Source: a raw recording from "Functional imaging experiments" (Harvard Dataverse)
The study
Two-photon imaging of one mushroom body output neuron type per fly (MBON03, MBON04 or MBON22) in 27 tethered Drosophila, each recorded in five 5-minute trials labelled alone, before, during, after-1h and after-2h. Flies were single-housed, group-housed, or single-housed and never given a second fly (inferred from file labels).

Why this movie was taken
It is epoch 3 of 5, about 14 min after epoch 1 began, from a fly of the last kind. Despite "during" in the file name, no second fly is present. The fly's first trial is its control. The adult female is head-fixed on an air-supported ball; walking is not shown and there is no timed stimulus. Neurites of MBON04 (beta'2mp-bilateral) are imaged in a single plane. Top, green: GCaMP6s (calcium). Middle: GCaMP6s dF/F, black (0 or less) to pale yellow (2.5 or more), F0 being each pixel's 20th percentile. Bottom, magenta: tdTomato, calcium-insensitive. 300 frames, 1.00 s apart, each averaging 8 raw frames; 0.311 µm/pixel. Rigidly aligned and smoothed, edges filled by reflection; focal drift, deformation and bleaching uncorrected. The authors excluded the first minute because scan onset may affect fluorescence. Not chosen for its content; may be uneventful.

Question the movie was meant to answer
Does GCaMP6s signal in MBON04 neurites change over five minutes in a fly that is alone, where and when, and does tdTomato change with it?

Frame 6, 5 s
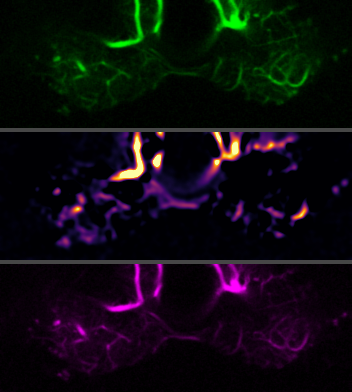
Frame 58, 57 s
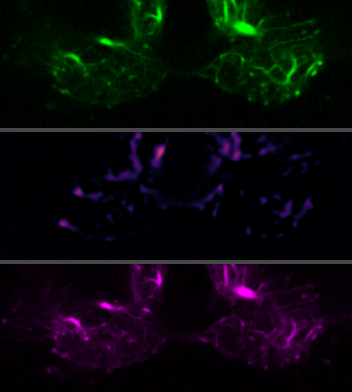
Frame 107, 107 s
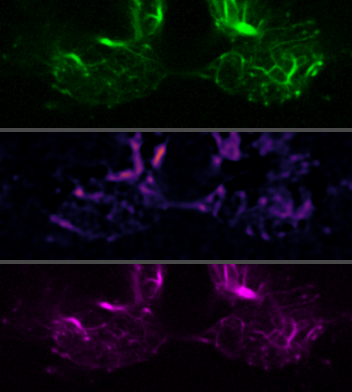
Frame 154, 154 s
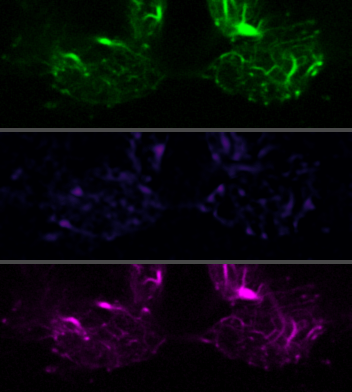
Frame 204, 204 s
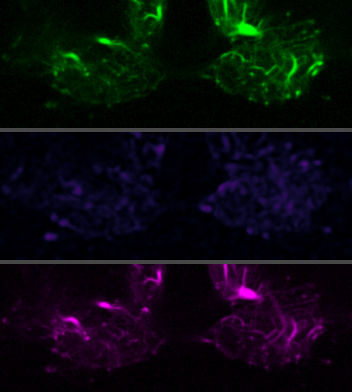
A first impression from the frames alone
Arbor calcium tends to rise a few seconds after the brain is displaced. Seen: the trunk slice sweeps into view at 106 s, and by 107 s arbor GCaMP6s is about 24% (right) and 38% (left) above its 105 s level with tdTomato unchanged or lower. The rise outlasts the shift and peaks again at 112 s after another small jolt. The largest later flares (131 and 136 s) precede a climb to about 147 s. The notes give r of about 0.3 at a 2-4 s lag, weaker but above chance in the two earlier trials. Established: walking raises activity across much of the fly brain (PMC10168698). Inference: one behavioural event, such as walking, grooming or proboscis movement, both moves the brain and engages MBON04. The modest correlation means many swings have no matching jolt.

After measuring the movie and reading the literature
Activity followed brain jolts in one trial only
In one five-minute recording of a lone fly, calcium in a memory-centre output neuron type rose after five of six sudden brain movements, but after only about eight of twenty similar movements in a later recording of the same fly, so brain movement does not generally predict the neuron's activity.

Stated first: the tests that would establish the proposed cause, alignment to walking, grooming or proboscis movement, and repetition in other flies, cannot be run here. The test that could be run, repetition in the same fly, came out against a general link.

The central event is real. At 106 s a different optical slice swings into view, and afterwards both arbors are brighter in the calcium channel. Frames 108-109 match those before the jolt in tdTomato (r=0.98), and there green is 25% (left) and 14% (right) higher with tdTomato within 1%. A second peak follows at 112 s. Over the six slice-changing jolts of this trial, 5 of 6 were followed by a rise. The mean log ratio rises 0.08, also after plane matching. Shuffling the jolt times gives p=0.0003, and counting each cluster once gives p=0.008. Against it, the 131 s jolt is followed by no rise, and at a looser jolt threshold nothing remains without the four named jolts.

The reported lagged correlation is not confirmed: about 0.12-0.14 and not significant here after detrending, and in the earlier trials it disappears with detrending.

An hour later the same fly shows 20 jolts of the same direction and mean size. The mean change is 0.006 (p=0.24), with 7-8 of 20 positive. Restricting to isolated jolts does not help, and an artificial rise of 0.08 added after each would have been detected, at half size. Pooling all 28 jolts is significant (p=0.001) but carried by the first six; the other 22 are not (p=0.18). The remaining trials have too few jolts.

Could the data handling have made it? Each frame averages about 1 s, so jolt frames mix planes and the order of jolt and calcium within a second is unresolved. Alignment is rigid and ratios come from 8-bit display values with gamma undone. Plane-matched frames argue against this producing the 106 s rise. A scattered-background change cannot be wholly excluded without a calcium-insensitive green control.

So jolts were followed by calcium rises in one trial of one fly, not generally. I favour coincidence with spontaneous swings (about 50%) only narrowly over an act- or state-specific link (about 40%), because chance is improbable in epoch 3 and the two trials differ (p=0.002).

The nearest paper opened, PMC10168698, shows brain activity rising with walking; a confirmed link would be another case of that. The source paper was not found.

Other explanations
1. State- or act-specific coupling, about 40%: some act both moves the brain and engages MBON04, while the rhythmic jolts of epoch 4 (displacement peak about 0.11 Hz) are a different act. For: the epoch 3 statistics and the epoch 3-4 difference. Against: shown in one trial of one fly; six jolts, about four independent clusters; low-baseline jolts in epoch 4 (n=6, +0.075) are ordinary against all low-baseline times (+0.041, sd 0.076); no behaviour.
2. Plane shift, about 5%: it does distort frames 106, 107, 111, 131, 136 (105 vs 107 tdTomato r=0.92), but the rise remains in plane-matched frames and residuals.
3. Jolts follow low calcium, about 5%: negative correlation before jolts in epochs 3, 4, 5 (p=0.01), but in 4 and 5 not significant after plane matching, and pooled pre-jolt level outside epoch 3 is -0.0005, p=0.50.
Slow drift shared by displacement and ratio probably produced the reader's correlations in epochs 1-2, not the 106 s rise.

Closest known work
Nearest: PMC10168698 (opened, passages): spontaneous walking accompanies a global rise in fly brain activity, and mushroom-body dopamine neurons track walking. Same general idea; differs in that walking was measured and MBON04 was not isolated in the passages read. PMC6395010 (opened, passages): global rise with walking, only small local rise with grooming, movement artefacts separated. PMC12214772 (opened, passages): green/red ratios against brain motion in larvae, and warning that such controls cannot exclude background artefacts; method only. PMC4637407 (abstract only): glutamatergic wake-promoting MBONs. Left as new: only that in one trial MBON04 calcium rose after 5 of 6 brain displacements.

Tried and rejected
Cannot be run: alignment to behaviour; other flies; a calcium-insensitive green control. Ran: plane-shift artefact rejected for the 106 s rise. Duplicate frames none; display saturation about 0.1% of pixels; the one bright-neurite control was 14% saturated, so I do not rely on it. Lagged correlation with three displacement and three ratio measures: no robust positive lag. Pre-jolt level matching does not explain epoch 3; leave-out is threshold dependent. Common plane axis in all movies: 20 like jolts in epoch 4, no effect. Isolation of jolts, injection test, cross-epoch null, interval shuffle. P values are uncorrected for the many tests. An earlier draft called the finding not real; the finer nulls of a check do not allow that for epoch 3.

